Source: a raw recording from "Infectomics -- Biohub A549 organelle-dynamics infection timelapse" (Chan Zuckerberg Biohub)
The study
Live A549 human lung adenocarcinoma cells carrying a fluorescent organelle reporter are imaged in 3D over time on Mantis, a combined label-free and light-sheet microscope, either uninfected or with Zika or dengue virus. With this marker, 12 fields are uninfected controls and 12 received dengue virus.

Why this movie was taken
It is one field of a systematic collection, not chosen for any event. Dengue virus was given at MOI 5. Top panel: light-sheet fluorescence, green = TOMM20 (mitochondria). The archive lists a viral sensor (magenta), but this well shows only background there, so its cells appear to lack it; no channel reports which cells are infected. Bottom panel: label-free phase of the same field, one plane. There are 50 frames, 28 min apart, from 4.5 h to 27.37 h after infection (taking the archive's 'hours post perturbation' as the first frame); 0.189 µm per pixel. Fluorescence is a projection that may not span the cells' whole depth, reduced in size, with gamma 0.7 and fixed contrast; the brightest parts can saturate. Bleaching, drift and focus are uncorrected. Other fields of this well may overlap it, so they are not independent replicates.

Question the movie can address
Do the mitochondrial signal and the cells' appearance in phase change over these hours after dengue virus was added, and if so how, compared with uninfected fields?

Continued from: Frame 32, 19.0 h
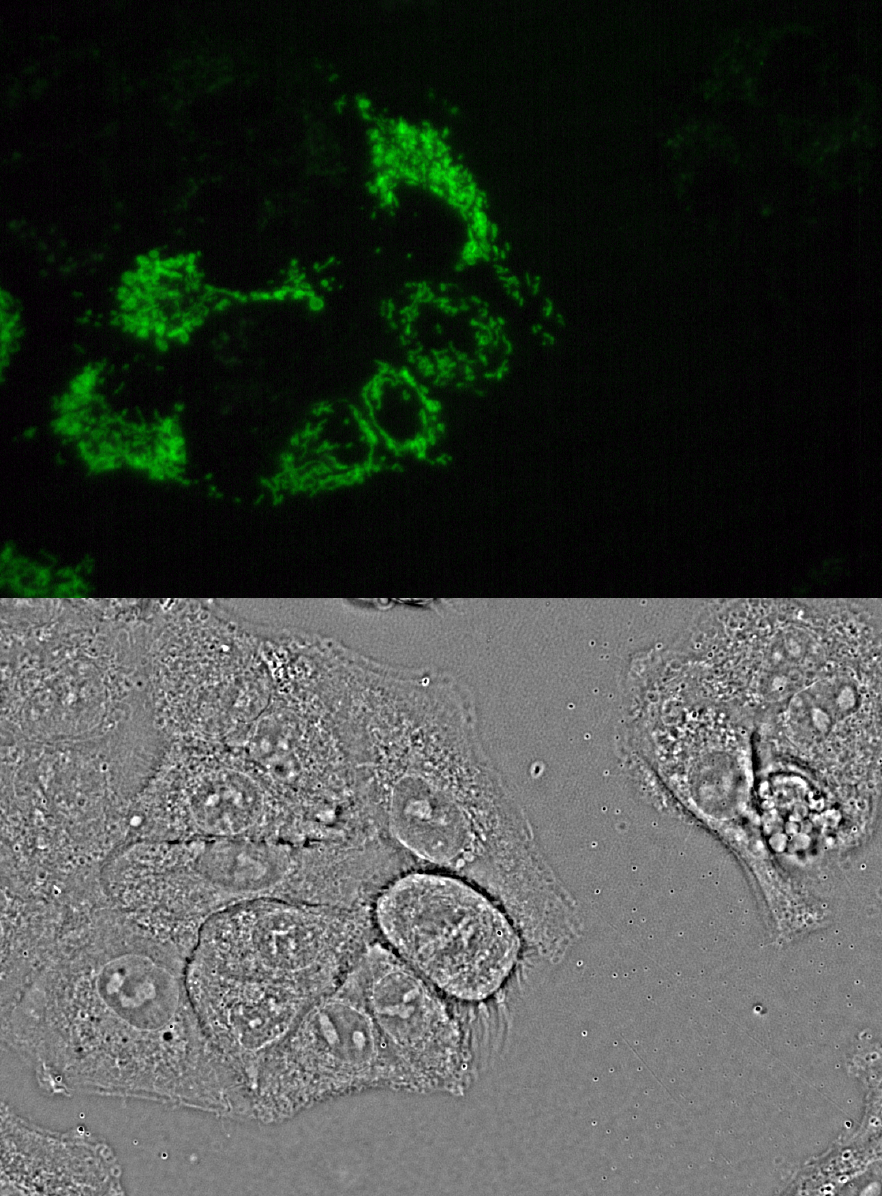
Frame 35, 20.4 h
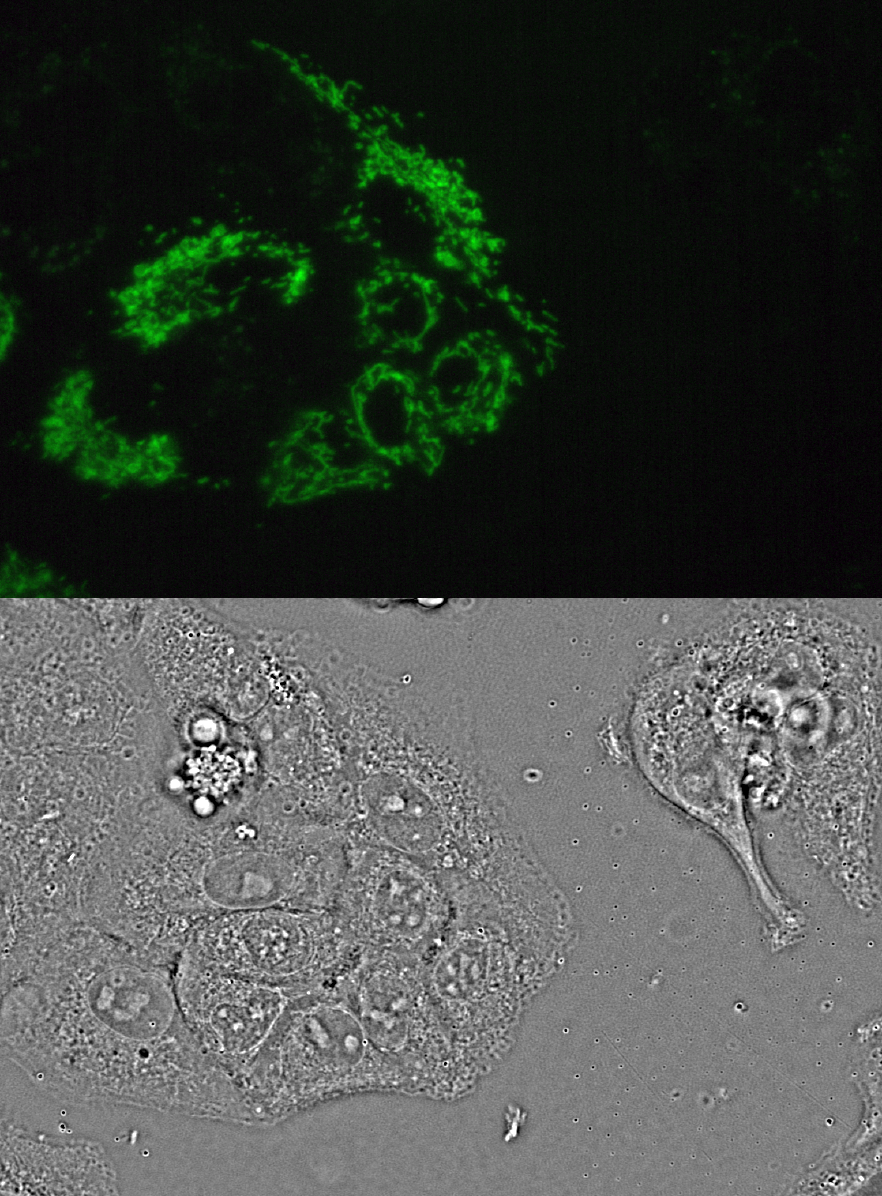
Death reaches the main colony while its neighbours keep dividing. The reporter-poor cell beside the elongated cell is flat with an intact nucleus at 19.0 h, a ball of refractile blebs by 19.4 h, and shrunken with swollen blebs by 20.4 h. This fits apoptosis, probably caspase-driven actomyosin contraction. In the small cluster, the blebbing mass breaks into refractile remnants without yielding daughters, strengthening the death reading; the adjacent cell draws into a smooth body with a long tail. Two deaths within about an hour need not mean dengue damage: one of three uninfected fields also loses two nearby cells within about an hour, and no marker shows which cells here are infected.

The elongated cell probably expands into the vacated space: its TOMM20-positive strand breaks by 19.4 h, and mitochondria then arc around the nucleus's opposite side, facing the corpse. A few of its mitochondria are already round or ring-shaped at 19.4–19.9 h, at the far tip and in the main mass.

The rounded free-edge cell has become two by 19.4 h, confirming mitosis. Both daughters surround their nuclei with threads by 19.9 h. Surviving reporter-bright cells show no shared mitochondrial collapse.

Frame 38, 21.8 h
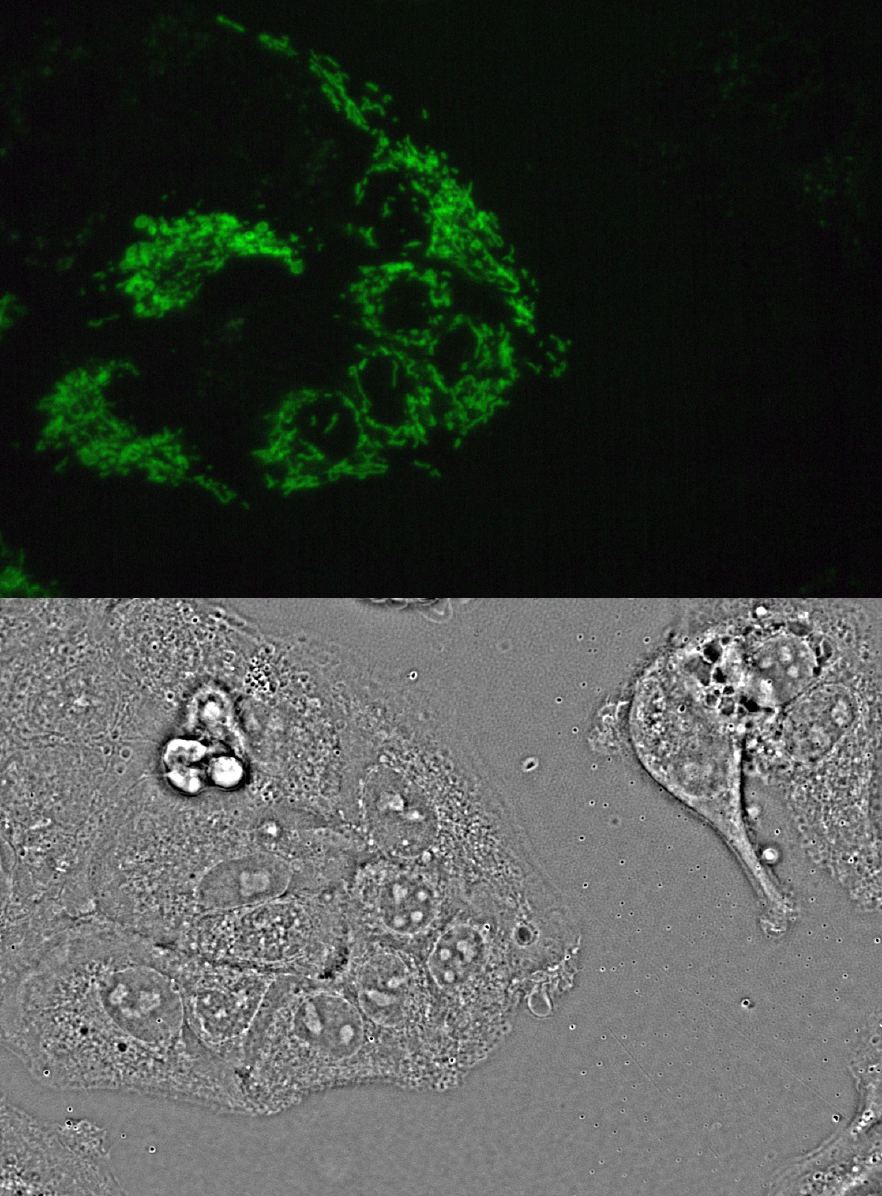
The elongated cell's mitochondria swell or curl further as they hold their new position. They still arc around the nucleus on the corpse-facing side, and the few rounded bodies present since 19.4 h give way to more: at 21.3 h a body about 2.3 µm across sits apart from the arc's tip, against threads about 1 µm wide, and by 21.8 h several enlarged spheres stud the arc and its tip. Local swelling, as with calcium or osmotic stress, is plausible; threads curled into balls could look similar. The four recent daughter cells keep threads around their nuclei, so this is not colony-wide. Rings and beads also occur in several cells of an uninfected field, so dengue is not needed to explain them.

The corpse coarsens from many small blebs at 20.8 h into a few large ones by 21.8 h, probably secondary necrosis as its membranes fail and take up water. In the small cluster, refractile remnants give way to dark, vacuole-like bodies beside intact nuclei; neighbours may be engulfing debris.

The colony's free edge throws up looped ruffles, with a round vesicle just inside by 21.8 h, possibly a macropinosome. I see no new mitosis or death.

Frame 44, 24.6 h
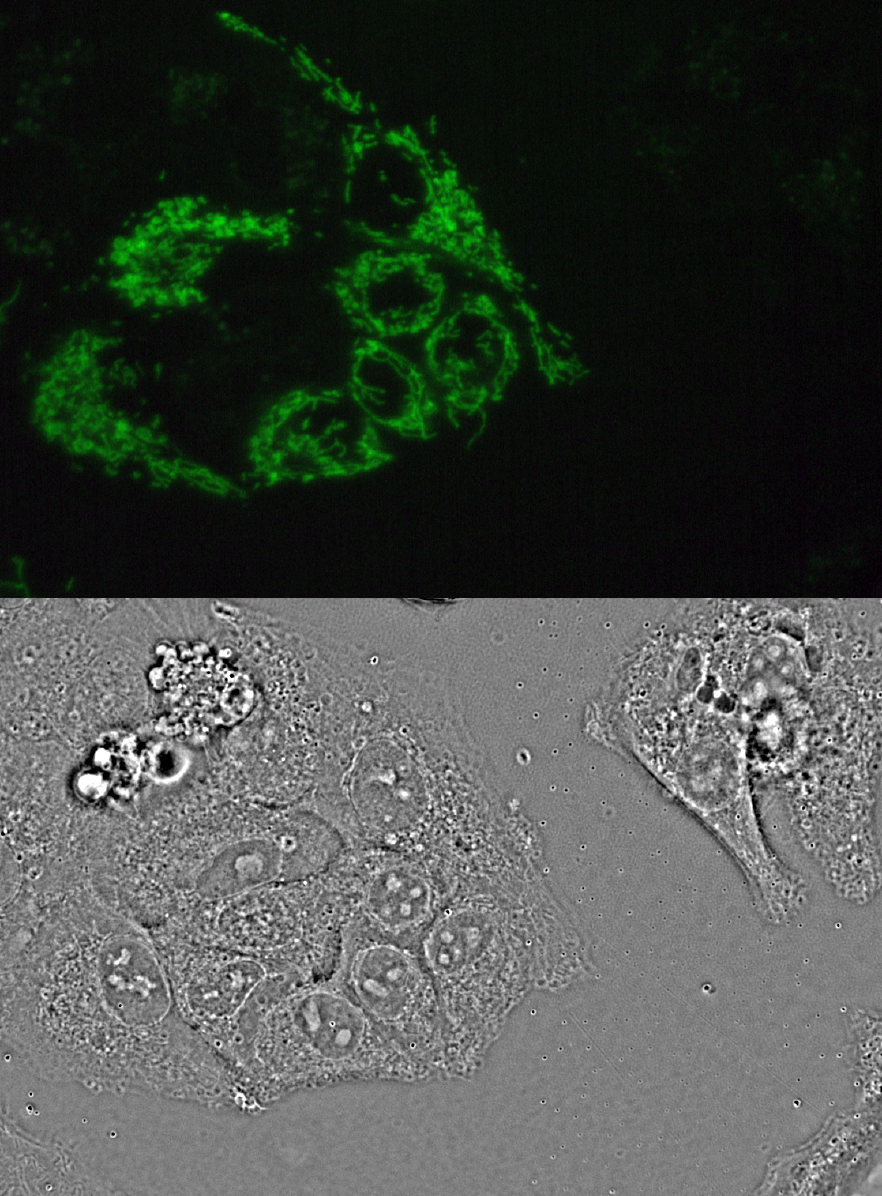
A second cell in the main colony now appears to die, probably one of the two reporter-poor sisters born at about 9.2 h. It is still flat at 24.1 h, but by 24.6 h it is a ball of refractile blebs touching the older corpse, as expected of abrupt apoptotic contraction, though a blebby mitosis remains possible until its fate is seen. The faint fluorescence there is probably weak reporter or autofluorescence concentrated by shrinkage. Dengue-induced death is plausible at this hour, but so is ordinary turnover, since corpses of this kind also form in an uninfected field.

The elongated cell meanwhile slowly recovers its mitochondrial shape. One sphere detaches from the arc's tip by 22.2 h, looks hollow and about 2.7 µm across at 22.7 h, and is still distinct at 23.7 h. Short rods and threads predominate by 24.6 h, though a few rounded bodies remain, so the swelling or curling was largely reversible. The four daughters retain long threads around their nuclei, arguing against a shared collapse.

In the small cluster, all three remaining nuclei persist. Dark vacuoles surround the upper one, and from about 23.7 h a compact refractile mass gathers at its border where the debris lay, more likely consolidated or partly engulfed remnants than a new death. The free edge replaces its looped ruffles with a flatter lamella, and mitochondria extend into its corner.

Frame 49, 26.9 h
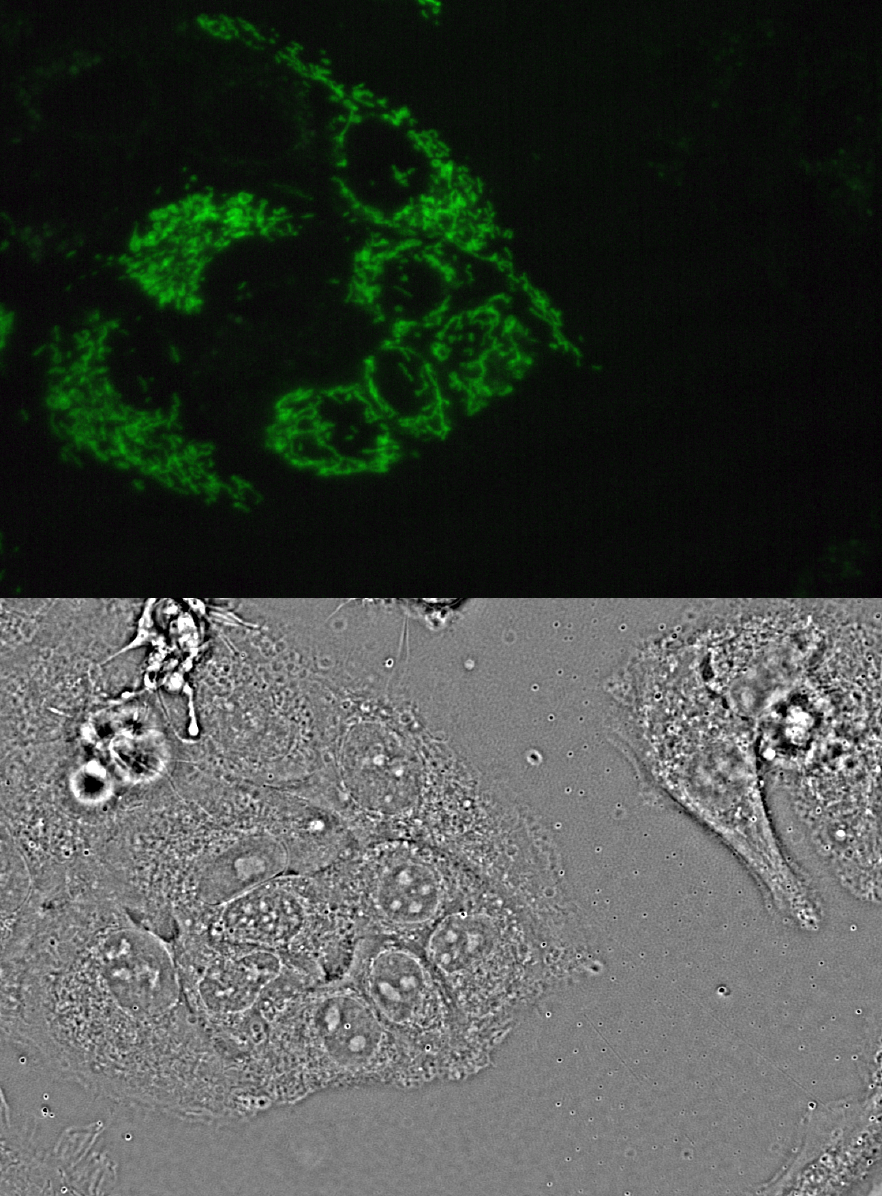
The second dying cell in the main colony now looks clearly apoptotic: its blebbing ball persists through 25.5 h without yielding daughters, so a blebby mitosis is unlikely. It shifts away from the older corpse by 25.0 h, probably because its adhesions have failed. From 26.0 h it sprouts thin, spiky, partly beaded projections, resembling the beaded apoptopodia that fragment late apoptotic monocytes in other work (PMC4490561). The older corpse is now a few large, swollen vesicles, fitting continued secondary necrosis. In the small cluster, the compact mass stays beside intact nuclei with little change, favouring debris over a newly dying cell.

The living neighbours keep intact nuclei with nucleoli. TOMM20-positive mitochondria in the outermost daughter change from a ring around the nucleus to a mesh spread across it, probably above or below it; its sisters keep perinuclear threads. The elongated cell packs short rods and threads into a broad crescent without renewed swelling. Death is therefore local, not accompanied by shared mitochondrial collapse. Dengue may contribute, but one of three uninfected fields also holds two corpses by this hour, so these few deaths cannot be assigned to it. I see no new mitosis.

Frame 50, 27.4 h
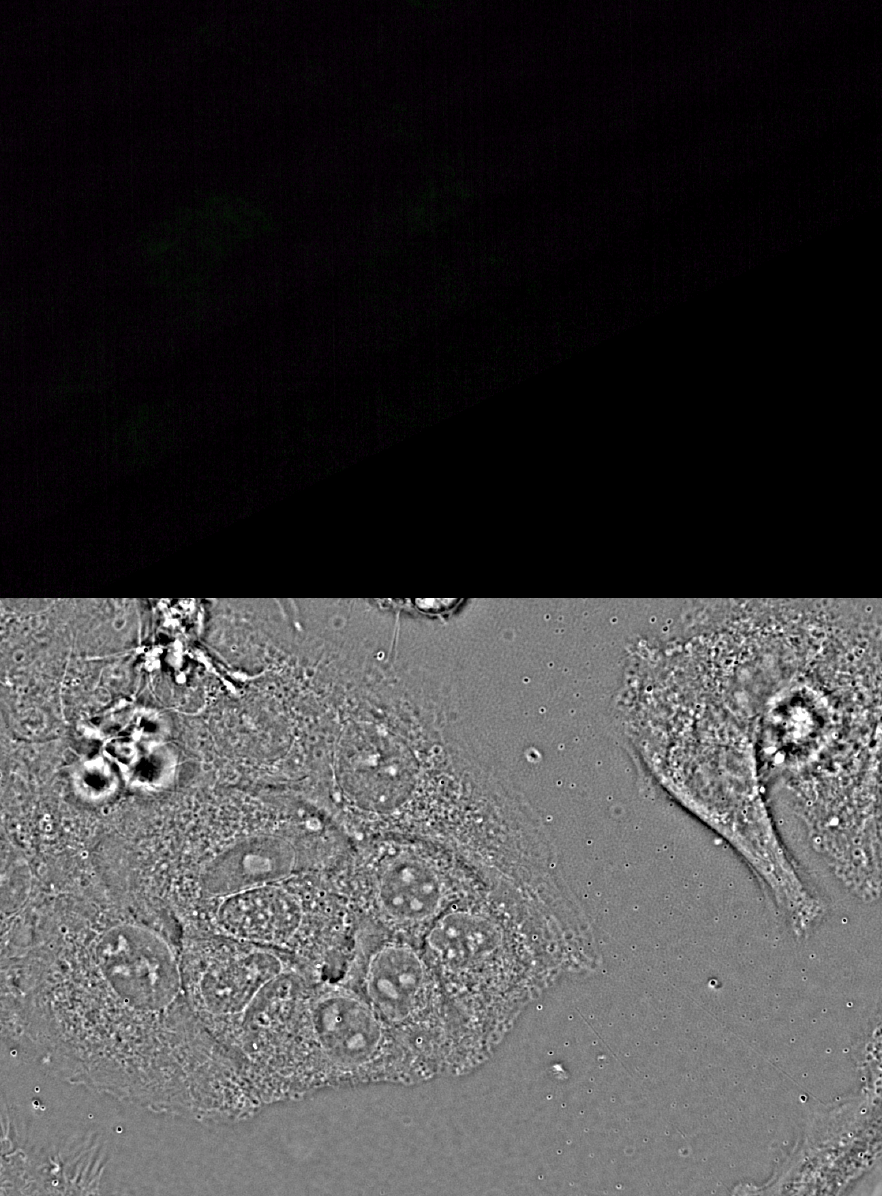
The living colony carries on essentially unchanged, so the near-total disappearance of TOMM20 signal is almost certainly not mitochondrial loss. Every reporter-bright cell goes dark within one 28 min interval, yet phase shows the same flat cells with intact nuclei, distinct nucleoli and a continuous margin. Simultaneous mitochondrial destruction or reporter degradation should not spare them all; the faint, defocused residue and a straight-edged empty region suggest that the light-sheet volume missed the cells. The signal also collapses at this same time point in two of three uninfected fields, which makes an acquisition fault the clear explanation. This time point therefore says nothing about mitochondria and should be left out of intensity comparisons.

The second corpse keeps its spiky projections and the older one its swollen vesicles, while the compact mass in the small cluster remains beside living cells. Through 26.9 h, the cells showed division-linked fragmentation, reversible local remodelling and scattered deaths, but no mitochondrial shift of a kind absent from uninfected fields. The few deaths here overlap with uninfected turnover, and only an infection marker in these cells could tie them to dengue.

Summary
A549 cells keep a colony growing while remodelling their mitochondria, whose outer membrane TOMM20 marks. Fusion, fission and, probably, microtubule transport reshape threaded networks as cells spread, divide and die. From 4.5 h the colony of about twelve cells is flat, and about five cells express the reporter strongly. Apparent divisions occur at 5.0–5.9, 6.4–7.3, 8.2–9.6, 15.7–16.2 and 18.5–19.4 h. In reporter-bright dividing cells, mitochondria become short pieces, probably through mitotic Drp1 activity, and threads surround the daughters' nuclei again soon after. One elongated cell splits its mitochondria into two pools (13.4–14.8 h) as its nucleus migrates about 15 µm, rejoins them by 15.2–15.7 h and separates them again by 19.4 h. It carries a few round mitochondria from 19.4 h and prominent spheres at 21.3–23.7 h that largely resolve by 24.6 h. Cells in apparent apoptosis appear at 19.0 h in the small cluster and at 19.4 and 24.6 h in the main colony, while neighbours keep intact nuclei. The signal loss at 27.4 h, with cells unchanged in phase, is an acquisition fault shared with some uninfected fields.

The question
Mitochondrial form and cell appearance do change, but little sets them apart from three uninfected fields. Bright cells show no lasting, shared elongation or collapse: threads or rods persist at 9.6, 21.8 and 24.6–26.9 h. Connected TOMM20-positive stretches become shorter on average between the first and last hours (length-weighted size about 37 to 21 µm), but they also shorten in the uninfected fields (32 to 22, 54 to 31 and 48 to 29 µm), so this drift cannot be credited to dengue; crowding and dimmer peaks may contribute. The clearest fragmentation, at 6.4 and 15.7 h, accompanies mitosis, and rings and beads also occur in uninfected cells. Total TOMM20 signal does not fall steadily through 26.9 h. Phase adds proliferation and three deaths (19.0, 19.4, 24.6 h); one uninfected field has two corpses by 21.8 h and two have none, so an excess here is possible but unproven. In another dengue well, whose cells carry the viral sensor, sensor signal fills most nuclei by 15.7 h and at least five dead masses accumulate by 26.0 h. This suggests that infection is widespread at this dose and that death may come mostly late, but those cells differ from these and no marker identifies infected cells here.

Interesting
First, the elongated cell's mitochondria form spheres 2–3 µm across, one lasting from about 21.3 to 23.7 h, while arcing toward a corpse, then largely recover. This could be transient swelling from calcium or osmotic stress, perhaps prompted by the dying neighbour; threads curling up is an alternative, and similar rings in uninfected cells argue against a dengue-specific cause. I am fairly sure of the shape change, but not its cause. Membrane-potential and calcium reporters, with laser-induced death of a neighbour, would test it.

Second, the second dying cell in the main colony first appears touching the older corpse and later grows spiky, partly beaded projections (26.0–27.4 h). Deaths could be spatially linked, and the projections could be apoptopodia; the projections are clear, but the link is weak. The two corpses in the uninfected field also lie close together. Annexin V, caspase inhibition and clustering statistics across many fields would help.

Third, dark, vacuole-like bodies replace remnants in the small cluster by 21.8 h, and a compact refractile mass later settles against an intact nucleus. Epithelial neighbours may be engulfing debris; confidence is low. A pH-sensitive corpse label and actin inhibition would test this.

